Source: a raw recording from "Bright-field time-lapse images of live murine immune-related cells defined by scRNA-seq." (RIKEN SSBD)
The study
The depositors filmed single live mouse cells in bright field, then isolated them with an automated cell picker and profiled each by single-cell RNA sequencing, which gave its type. One set covers three cell lines (T cell, leukemia, hematopoietic progenitor); the other covers primary peripheral blood mononuclear cells (CD4+ T, CD8+ T and B cells).

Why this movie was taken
It is one recording of many, made to pair label-free time-lapse images with a sequencing-based cell type. It shows one primary mouse CD4+ T cell. Nikon Ti2-E inverted microscope, 20x objective, one focal plane, greyscale; there is no reporter, and brightness is optical contrast that depends on focus. 30 frames, 1 min apart, 0 to 29 min. The field is a 32 x 32 µm crop, enlarged 4x (0.08 µm per pixel as shown; originally 0.32), so the enlargement adds no detail. The crop appears to be re-centred on the cell in each frame (inferred), so travel cannot be read. Fixed contrast; no frames dropped or averaged. No treatment, stimulus or control is recorded; medium, temperature and substrate are unknown.

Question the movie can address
What do the cell's outline, size, internal texture and optical contrast look like over 29 minutes, and do they change?

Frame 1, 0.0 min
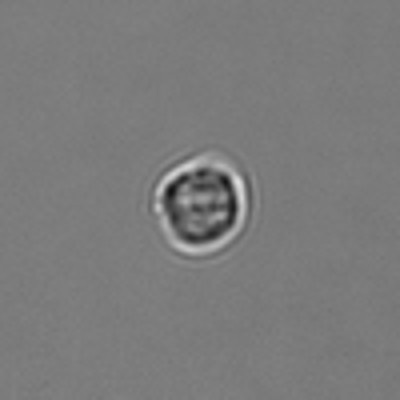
This is a single mouse CD4+ T cell from blood, identified by later sequencing rather than by anything visible here. Such cells, known from other work, are mostly quiescent: a compact nucleus fills most of the cell, leaving a thin shell of cytoplasm with a few mitochondria. Beneath the membrane, an actin-myosin cortex, tied to the membrane by ERM proteins, holds the cell round. Folds and microvilli store spare membrane, and local actin growth or loosening of the cortex lets the cell push out a lamellipodium or bleb. With no recorded stimulus or control, the movie probes spontaneous behaviour: whether shape, size and texture hold steady over 29 minutes.

The cell now looks compact and intact, about 7 to 8 µm across including its bright rim, as expected for a small, unactivated lymphocyte, although size alone cannot prove quiescence. Its sharp, continuous refractile border suggests an intact membrane. The mottled interior probably reflects clumped chromatin and overlying organelles, mixed with focus-dependent diffraction. The cell is not perfectly round: one side rises into a low, blunt, pale peak, probably a thin protrusion or small bleb, and a tiny bright knob sits on another flank, perhaps a microvillus cluster, a small bleb or attached debris. One frame cannot show whether either is growing or retracting.

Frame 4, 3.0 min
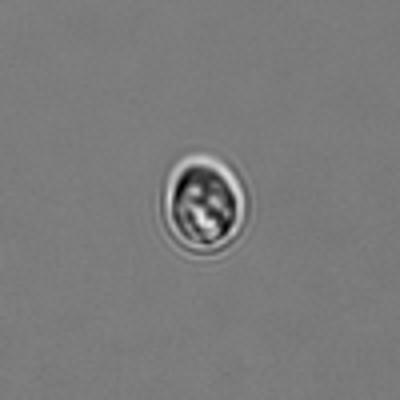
The T cell is actively reshaping on a scale of a minute, so its roundness is not fixed. The bright knob is gone by 1 min, while the pale peak sinks to a low, faint corner at 1 min and is gone by 2 min. This fits short-lived protrusions drawn back by the cortex. The internal pattern is largely kept over these two minutes with only a slight turn, so a large roll is an unlikely reason for the loss of the peak; the knob could have been debris that came off. One flank briefly loses its crisp rim at 2 min.

The largest change comes in the last minute: the nearly round cell becomes an egg, about 6 µm wide but still nearly 8 µm long. Uneven actomyosin tension could squeeze it this way, and early polarization is possible, but no lamellipodium or uropod is visible. The smaller outline does not prove volume loss, because depth is unseen. Internal contrast roughly doubles as bright patches appear, and the rim thins around the pole beside them. Such a large joint change most likely reflects a shift in focus, height or orientation, so the patches need not be new structures. The border weakens there but is not clearly broken, so the cell is probably intact.

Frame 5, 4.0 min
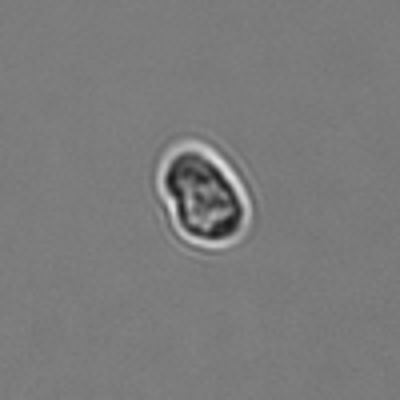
The T cell is now bending and lengthening, which makes active cortical remodelling more likely than simple rolling. In one minute the egg becomes a kidney shape about 9 µm long and 6 µm wide, with a shallow notch on one flank and a nearly straight flank opposite. Uneven actomyosin tension probably draws in the notched side while cytoplasm pushes into the narrower lobe beyond it. A rigid cell turning to show an existing dent is less likely but cannot be excluded.

The narrower lobe has a smoother end and the broader one holds most of the mottled texture, perhaps because the nucleus sits mainly there. This could be early polarization, but there is still no thin lamellipodium or uropod to mark a front or rear. The one-sided notch gives no evidence of division. The brightest internal patches have faded, supporting the view that they were optical effects of shape, orientation or focus. The unbroken border suggests the cell remains intact.

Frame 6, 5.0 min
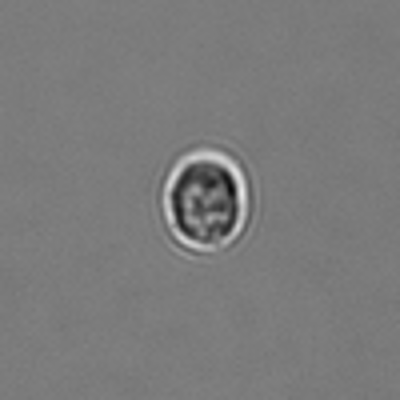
The T cell has relaxed out of its kidney shape, so the bend was a reversible deformation rather than the start of a stable front and rear. Within a minute the notch is gone, the narrower lobe has merged into a smooth oval, and the cell has shortened to about 8 µm while widening to nearly 7 µm. Probably the local actomyosin contraction let go, and cortical tension with cytoplasmic pressure rounded the cell. Rolling could also hide a notch, but the dark and pale internal patches keep roughly the same arrangement, which argues against a large roll.

At one pole the refractile rim is now interrupted by a small, pale gap that reaches slightly into the dark margin. This might be a tiny protrusion, a membrane fold or a local cortical change. Rupture seems unlikely because the cell keeps its strong contrast and nothing visibly spills out, but one frame cannot settle its cause.

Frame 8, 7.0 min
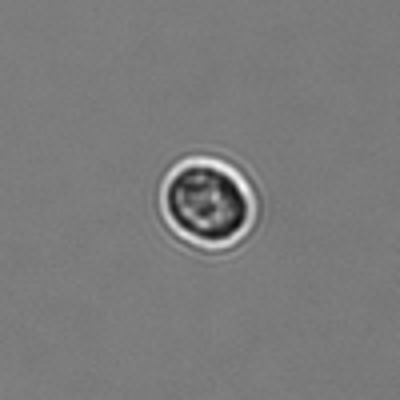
The T cell keeps its compact oval form while its long axis swings by roughly 55 degrees, about 40 of them in the last minute, and its internal pattern changes. Length and width stay near 8 and 7 µm, so this looks like turning or redistribution of cortical tension rather than renewed elongation. Pure spinning in the focal plane is unlikely to explain it all, because the internal patches do not simply rotate with the outline. The cell probably rolls partly out of plane, reshapes, or does both.

The mottled material now appears off-centre, beside a broad, smoother dark crescent at one end and along one flank. The nucleus and organelles may have shifted, leaving a thicker cytoplasmic margin there. However, the cell's rim has been brightest toward this general side in every frame so far, whatever its shape, so uneven illumination probably exaggerates the crescent. No lamellipodium or uropod accompanies it, so polarity remains unproven.

The gap in the rim had closed by 6 min, which favours a transient fold or small protrusion, or an optical effect, over lasting membrane damage.

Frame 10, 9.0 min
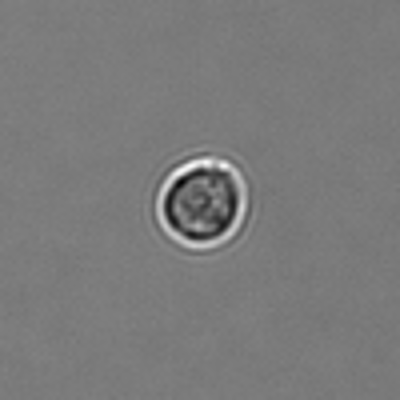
The T cell rounds up and then begins to deform again along a different axis, so its cortex seems to keep returning toward a sphere without settling there. By 8 min it is nearly circular, about 7 µm across, as expected if cortical tension evens out. By 9 min it is slightly egg-shaped, with a blunt corner at one end, and its long axis lies roughly across the one it had at 7 min. Without a stable axis or a lamellipodium, sustained polarization looks less likely, though rolling could contribute.

The broad dark crescent has given way to a more even margin and the interior has lower contrast, so the earlier off-centre arrangement was temporary or depended on orientation and focus.

At the blunt corner the refractile rim is broken by a small gap, with a dark spot just inside. This resembles the gap at 5 min and is probably another small fold, bleb or protrusion seen nearly end-on. Whether it is the same site cannot be told. The cell keeps its size and strong border, which argues against rupture.

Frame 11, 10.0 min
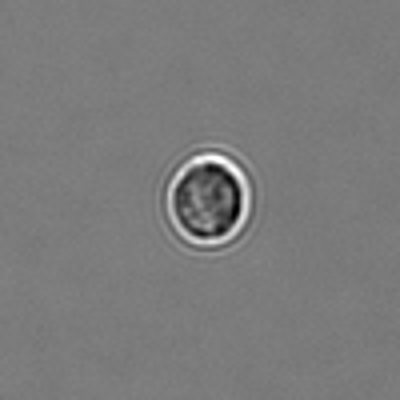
The T cell smooths its blunt corner into an even oval, about 7.5 µm long and a little under 7 µm wide, so this deformation too was small and short-lived. The gap in the rim has closed within a minute, as the one at 5 min did. A small fold or bleb drawn back by the cortex would explain this, as would one rolled out of view; lasting membrane damage would not.

The cell's contents again look lopsided: the dark margin is thick along one flank and thin on the opposite one, where pale, mottled material now reaches close to the border. The thick margin lies on nearly the same side as the crescent at 7 min although the cell has changed its long axis in between, and the rim has been brightest on that general side throughout. Uneven illumination therefore explains this pattern at least as well as a shifted nucleus. The rim and its outer fringe are also stronger, so a change in cell height or focus probably contributes. With no lamellipodium or uropod, the asymmetry is not good evidence for polarization.

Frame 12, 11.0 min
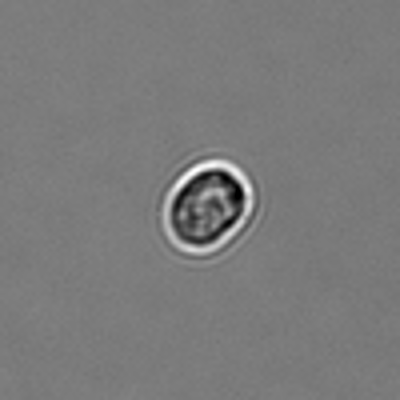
The T cell lengthens again, so its cortex is repeatedly deforming and relaxing rather than settling into a sphere. Within a minute the even oval becomes an oblong about 8 µm long and a little over 6 µm wide, tilted from its previous axis. One flank is almost straight, like a milder form of the 4 min bend. Stronger actomyosin tension along that flank probably flattens it while cytoplasm shifts toward the ends. Rolling of an already uneven cell could add to this, but the narrowing and flattening together favour real deformation.

The contents are rearranged too: a pale, hooked band now curves around a darker centre, and the margin is darkest at one end, next to the flattened flank. The band could trace the edge of the nucleus or organelles beside it, but bright field cannot identify it. Both ends remain blunt, with no lamellipodium or uropod, and the continuous rim suggests an intact cell.

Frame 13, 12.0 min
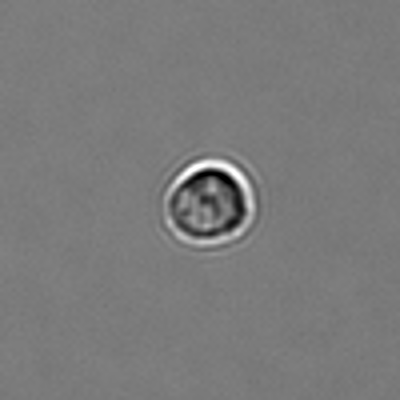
The T cell shortens and widens back toward a round shape, so the 11 min elongation was another reversible deformation. Within a minute the oblong becomes a blunt, three-cornered dome about 7 to 7.5 µm across. The formerly straight flank now bulges into a low corner, while the flank opposite has flattened. The cortex probably let go on one side and tightened on another, moving cytoplasm into the relaxed region. A lopsided cell rolling partly out of plane could give a similar outline.

The pale hooked band is gone, replaced by a small dark central patch among pale streaks. That makes the band unlikely to have been a fixed nuclear boundary seen from an unchanged angle. The dark margin has spread into a broad arc with a bright rim beside it, while the rim fades on part of the opposite side. This is the side that has been brighter in most frames, but the difference is now about twice as strong, so tilt or uneven thickness probably adds to the uneven illumination. The cell still shows no lamellipodium or uropod, so lasting polarity remains unsupported.

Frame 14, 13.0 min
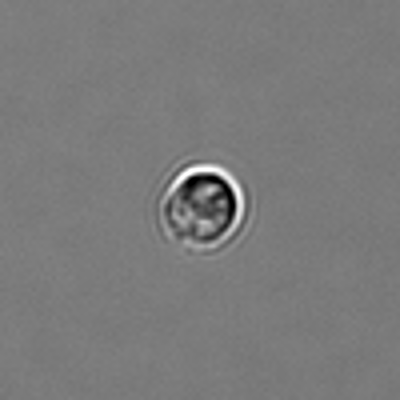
The T cell draws in its bulging corner and shrinks in outline to about 7.2 by 6.2 µm, while roughly a third of its border, on the side away from that corner, loses its crisp rim. Renewed cortical tension probably rounded the corner. Across the cell, the refractile rim is weak and broken by a small gap, with dark material just inside, much like the gaps at 5 and 9 min. Another small fold, bleb or thin protrusion may lie at the gap, and so long a faint flank suggests that this side is thinner or at a different height. Both earlier gaps closed and the cell keeps strong contrast elsewhere, so rupture is not the best reading.

A thick dark margin lies opposite the gap, while pale, mottled material reaches close to the weakened flank. This has the same direction as the optical bias seen since the start but is far stronger, so tilt or uneven thickness probably adds to it. The internal pattern is otherwise largely kept from 12 min, which argues against a large roll. The nucleus need not have moved. Whether the faint flank becomes a sustained protrusion will test for polarity.

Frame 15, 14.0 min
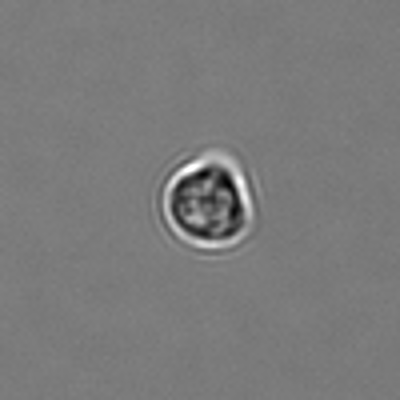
The T cell now pushes out a blunt, pale cap on the side roughly opposite the flank that weakened at 13 min, and that flank has regained a continuous rim. The earlier weak spot was therefore short-lived and did not become a cell front, and its recovery again argues against rupture.

The cap raises the outline by about half a micrometre and lengthens the cell to about 8 µm. Its pale zone is roughly 1.5 µm deep, against about 1 µm for the ordinary rim on that side a minute earlier. It contains none of the mottled material, so it is probably thin, organelle-poor cytoplasm: either a small bleb, where the cortex loosened and internal pressure pushed the membrane out, or a short actin-driven protrusion. Both flanks beside it have flattened, which fits tension drawn toward the peak. It resembles the peak at 0 min, which sank away within two minutes.

A small dark spot within pale material stays in nearly the same place, which makes a large roll less likely, though a tilt could still contribute. Whether the cap persists will help tell polarization from another passing protrusion.

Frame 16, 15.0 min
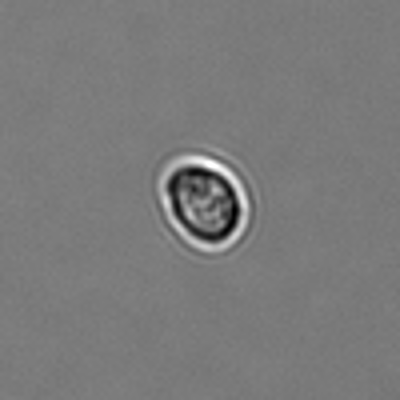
The T cell loses its cap from the place where it stood, within a minute, so the cap did not become a stable front there. The cell is now a fairly smooth oval, just over 8 µm long but only about 6.5 µm wide, with its long axis tilted away from the direction in which the cap pointed. If the cap was a bleb, a rebuilt actomyosin cortex probably pulled the membrane back; in other cells blebs swell within 10 to 30 s and retract over 1 to 2 min (PMC4632591). If it was actin-driven, its filaments probably disassembled.

The protrusion may instead have moved. The broader end, about 50 degrees round the cell from the former cap, stands out by a similar half micrometre and carries a thicker, paler rim with a slight kink beside it. A bulge sliding along the cortex, or a partial roll, would look like this; one interval cannot separate them from a new bulge. There is no clear lamellipodium.

A dark margin now surrounds the contents almost evenly, and the interior looks finer. The cell may have become more uniform in height, but tilt or a focus shift could do the same. The dark spot at 14 min can no longer be followed, so roll is harder to dismiss.

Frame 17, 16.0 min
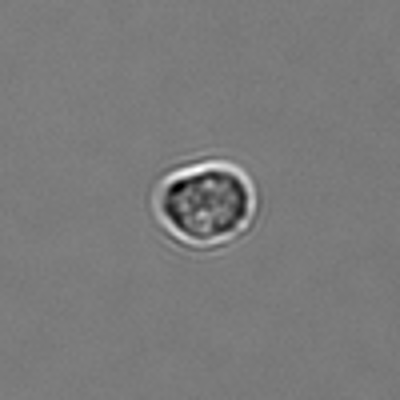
The T cell changes from a smooth oval into a blunt, uneven polygon within a minute, so its cortex is again under uneven tension. It stays about 8.3 µm long and 6.5 µm wide, while its long axis swings by roughly 60 degrees. One flank becomes straight to slightly hollow, which fits local actomyosin contraction pushing cytoplasm toward the ends, although rolling probably contributes to so large a swing.

The narrower end carries a broad, faint rim and stands out by about half a micrometre. It lies roughly another 50 degrees round the cell from the pale end at 15 min, in the same sense as the step from the 14 min cap. One bulge may therefore be travelling around the cortex, or the cell may be rolling with it; separate bulges forming in turn are also possible. A very dark spot just inside, beside the hollowed flank, could be a thickened fold or dense cytoplasm, or simply focusing by the sharper curvature there. On the opposite side, a small bright knob in the rim is probably a tiny bleb or membrane fold.

The dark margin has become patchy and the contents finely granular and lower in contrast, so the even margin at 15 min was also temporary. Neither end is a clear lamellipodium or uropod.

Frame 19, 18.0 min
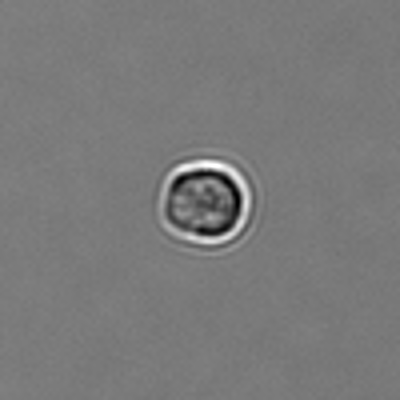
The T cell rounds up again over two minutes, so the uneven tension seen at 16 min also relaxes. The hollow flank swells outward by 17 min, and the narrower end, still pointed then, is blunt by 18 min. The cell shortens from about 8.3 to 7.6 µm while its width stays between 6.5 and 7 µm. Probably local actomyosin contraction let go first, then cortical tension drew in the tapered end. The cell may also have become taller, as the stronger dark margin and outer fringe hint, but focus could do the same.

The small knob is gone by 17 min, as expected for a passing bleb or fold, and the very dark spot no longer stands out, so it was probably tied to the curvature there.

The bulge at the narrow end sinks to about half its height but stays on the same general side of the cell. At 18 min that side still has a faint rim and a thin dark margin with mottled material close to it. It may be shallower or tilted, and it faces away from the side where the rim is usually brightest, so uneven illumination weakens it further. Without a distinct protrusion it is not evidence of a cell front.

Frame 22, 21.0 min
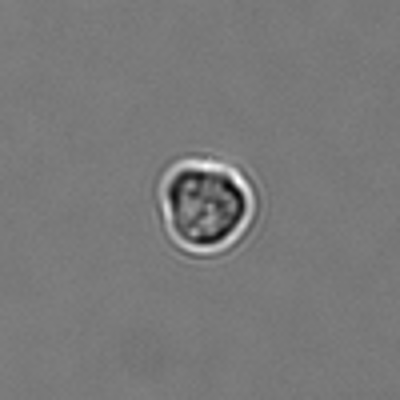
The T cell completes its rounding and then breaks symmetry again. By 19 min it is almost circular, about 7 µm across with an even margin, so the faint side at 18 min was a passing tilt or shallow region, not a cell front.

Within the next minute the cell pushes out a blunt peak with a broad, pale tip and straightened sides, reaching nearly 8 µm long. The dark margin also tapers into the peak, so the cell body probably deforms beneath a thin bleb or short actin-driven protrusion. By 21 min the peak has flattened into a wide, low lobe, while shallow dents beside it leave a three-cornered outline. Cortical contraction has probably drawn the tip back and pinched the neighbouring flanks; a sideways shift of the same protrusion, or rolling, could look similar.

Internal contrast dips as the peak forms and partly recovers by 21 min, through rearrangement or focus. The rim stays continuous apart from a faint stretch at 20 min, and this third short-lived peak again fails to establish a stable front.

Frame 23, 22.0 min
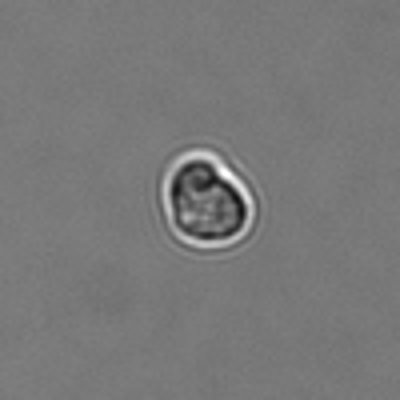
The T cell deforms strongly again: one corner of its three-cornered outline swells into a rounded lobe while the flank beside it pinches inward. In one minute the cell lengthens from about 7.5 to 8 µm and narrows slightly, becoming pear-shaped. Local actomyosin contraction probably deepens the notch and pushes cytoplasm into the lobe, much as in the 4 min bend. Unlike the pale cap at 14 min, this lobe has its own dark margin and internal texture, so it probably carries cell body rather than being only a thin membrane bulge.

From the notch, a dark hook curls into the cell around a small pale area. It may be a surface crease or the edge of a displaced nucleus or organelle, though sharp curvature could also focus light there. The rest of the internal pattern cannot be matched to that at 21 min, so a partial roll cannot be excluded. The one-sided pinch does not indicate division, and whether the lobe lasts will test for polarity.

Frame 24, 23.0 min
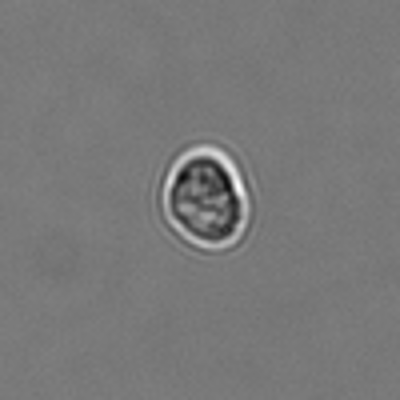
The T cell's pinched notch opens into a shallow dent that sits farther along the same flank, while the lobe broadens and merges with the cell body. The pear shape therefore lasted about a minute as a distinct form, although the cell has not rounded: it is now a tapered oval about 8.4 µm long and a little under 7 µm wide. The contraction at the notch probably eased, letting cytoplasm and perhaps part of the nucleus fill the lobe. The dent may be the same constriction shifting toward the broader end. Actomyosin waves that travel toward the cell rear deform swimming fly fat body cells in this general way (PMC12148041), but one interval cannot separate a moving constriction from a new dent or a partial roll.

The dark hook has broken up into a small spot and streaks, which favours a crease or optical effect of the notch over a fixed nuclear edge. The opposite flank has flattened, suggesting that tension has shifted there. Both ends stay blunt, without a lamellipodium or uropod, so the elongation is still not evidence of stable polarity.

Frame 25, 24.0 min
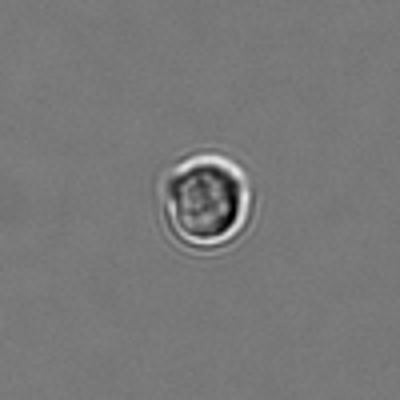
The T cell pulls in its long axis and rounds up within a minute, so the elongation that began at 22 min was also reversible. It shortens from about 8.4 to about 7.5 µm and stays a little under 7 µm wide, while the dent fills out. Actomyosin tension probably evened out around most of the cortex, returning cytoplasm to the centre. The smaller outline may mean the cell became taller or tilted, rather than lost volume.

The rounding is incomplete: on the flank opposite the former dent, dark material reaches outward into a low corner where the refractile rim fades over roughly 2 µm. This is wider than the small gaps at 5 and 9 min, though shorter than the faint flank at 13 min, and probably also marks a fold, bleb or thin protrusion, or a sloping edge out of focus. With strong contrast elsewhere and no visible spillage, rupture is not favoured, though closure of the gap would be the better test.

The dark margin is now thickest on the opposite side, as at 13 min. That is the side that has been darker and brighter-rimmed in most frames whatever the cell's orientation, so uneven illumination, with added tilt, explains it better than shifted contents.

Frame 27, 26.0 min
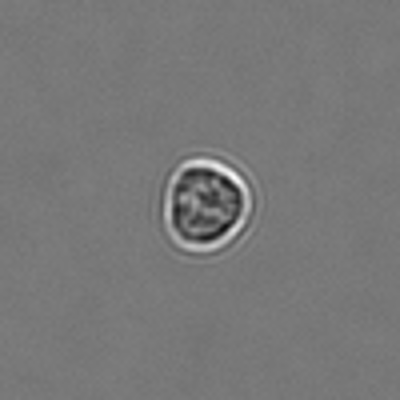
The T cell stretches and recoils within two minutes, another strong but reversible deformation. By 25 min it is a tapered club nearly 9 µm long and about 6 µm wide, with one flank straight to slightly hollow. Actomyosin tension along that flank probably squeezed cytoplasm into the narrow end. Mottled texture extends into this lobe, so it is more than an empty membrane bleb, but its weaker rim and thin dark margin suggest that it is shallower than the body.

By 26 min the lobe has been drawn back, leaving a blunt, three-cornered cell about 7.5 by 7 µm. The brief taper resembles a polarized lymphocyte, yet it did not last and showed no clear lamellipodium or uropod. The rim gap at 24 min closed within a minute, which favours a fold or small protrusion over rupture; the lobe formed away from that site, unless the cell rolled.

The margin is now more even and the contents are sharply mottled, through rearrangement, tilt or focus.

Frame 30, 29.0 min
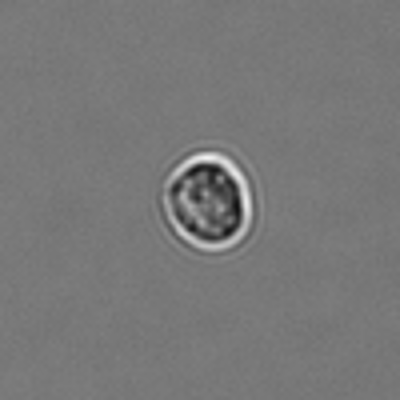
The T cell rounds up and breaks symmetry again, ending the movie still remodelling. By 27 min the three-cornered outline is almost circular, about 7.3 µm across, with only a low peak, so cortical tension has probably evened out. By 28 min the peak has flattened, while a small rim gap and a shallow bulge appear on another flank.

In the last minute the cell lengthens to about 8 µm, that gap closes, and a low corner with a faded rim forms roughly opposite. A dark spot and its pale neighbour barely move, which favours local cortical deformation over a large roll. The corner is probably a shallow fold or small protrusion, but its fate goes unseen.

Over 29 minutes the cell has stayed intact and compact, with reversible changes lasting mostly one or two minutes and no net growth evident. Its cortex is probably active without sustaining a front and rear. Texture tracks orientation and focus as well as contents, so neither activation state nor cell type can be read from it here.

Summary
A small CD4+ T cell holds its shape through a balance: its actomyosin cortex pulls inward, cytoplasmic pressure pushes out, and folds supply spare membrane. A local rise in tension can bend the cell and drive its contents elsewhere; a local weakening or actin growth can push out a protrusion. Over 29 minutes this cell shifted that balance repeatedly, probably by active cortical remodelling, although rolling may have contributed. It bent into a kidney shape about 9 µm long at 4 min, flattened into an oblong at 11 min, became pear-shaped at 22 min and stretched to nearly 9 µm at 25 min. Each form relaxed within one to three minutes, and the cell was nearly circular at 8, 19 and 27 min. Pale, blunt peaks at 0, 14 and 20 min left their places or flattened within one or two minutes; after the 14 min cap, a bulge of similar height stood progressively farther round the cell at 15 and 16 min. The cell stayed intact and ended as a roughly 8 µm oval with a faded corner, showing no lasting front or rear.

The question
The movie answers this partly. Outline clearly changes: low peak at 0 min, blunt egg at 9, capped dome at 14, three-cornered form at 21 and oval at 29. Size stays within a narrow range, about 7 to 9 µm long and 6 to 7 µm wide, without evident net growth; volume is unknown because depth is unseen. Internal contrast fluctuates without a one-way trend: it peaks sharply at 3 min and is lowest near 1 and 20 min. The rim's brightest part gains about a third between the first seven minutes and the middle of the movie, then eases, as a slow change in focus or cell height would cause. The rim is brightest, and usually the dark margin thickest, toward nearly the same side throughout. Other cells in the dataset, even nearly round ones, have their own fixed bright side, so this is mainly uneven illumination and not polarity. One focal plane cannot separate shifted contents from tilt, rolling or focus. Shape activity also differs within a type: two other CD4+ T cells sampled here deform strongly, one with repeated thin ruffled protrusions, while a third CD4+ T cell and two B cells stay nearly round. So few cells cannot show which features distinguish CD4+ T cells.

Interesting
1. The cell forms two kinds of bulge: a pale cap without mottled texture (14 min) and lobes carrying cell contents (22 and 25 min). These might be membrane blebs and contraction-driven lobes. In other cells blebs swell in 10 to 30 s and retract over 1 to 2 min (PMC4632591), and lowering Arp2/3 in T cells triggers blebbing (PMC7028084). Confidence in the difference is low to moderate, because the pale rim is always widest on the cap's side; in the mechanism, low. Imaging F-actin and membrane every few seconds, with myosin or Arp2/3 inhibitors, would test it.

2. From 14 to 16 min the main bulge shifts about 50 degrees per minute in one sense around the cell, keeping a height of about half a micrometre, then sinks by 18 min. It might be one protrusion or contraction travelling around the cortex. Confidence is low: three frames, and a roll or separate bulges would look alike. Over the whole movie the bulges favour no direction. Imaging every few seconds in 3D, with a surface landmark, would test this.

3. The cell breaks symmetry repeatedly without keeping an axis. It might lack a cue or adhesion needed to stabilize polarity. Confidence in the behaviour is moderate to high, in the cause low. Adding chemokine or ICAM-1, with unstimulated and fixed-cell controls, would test it.

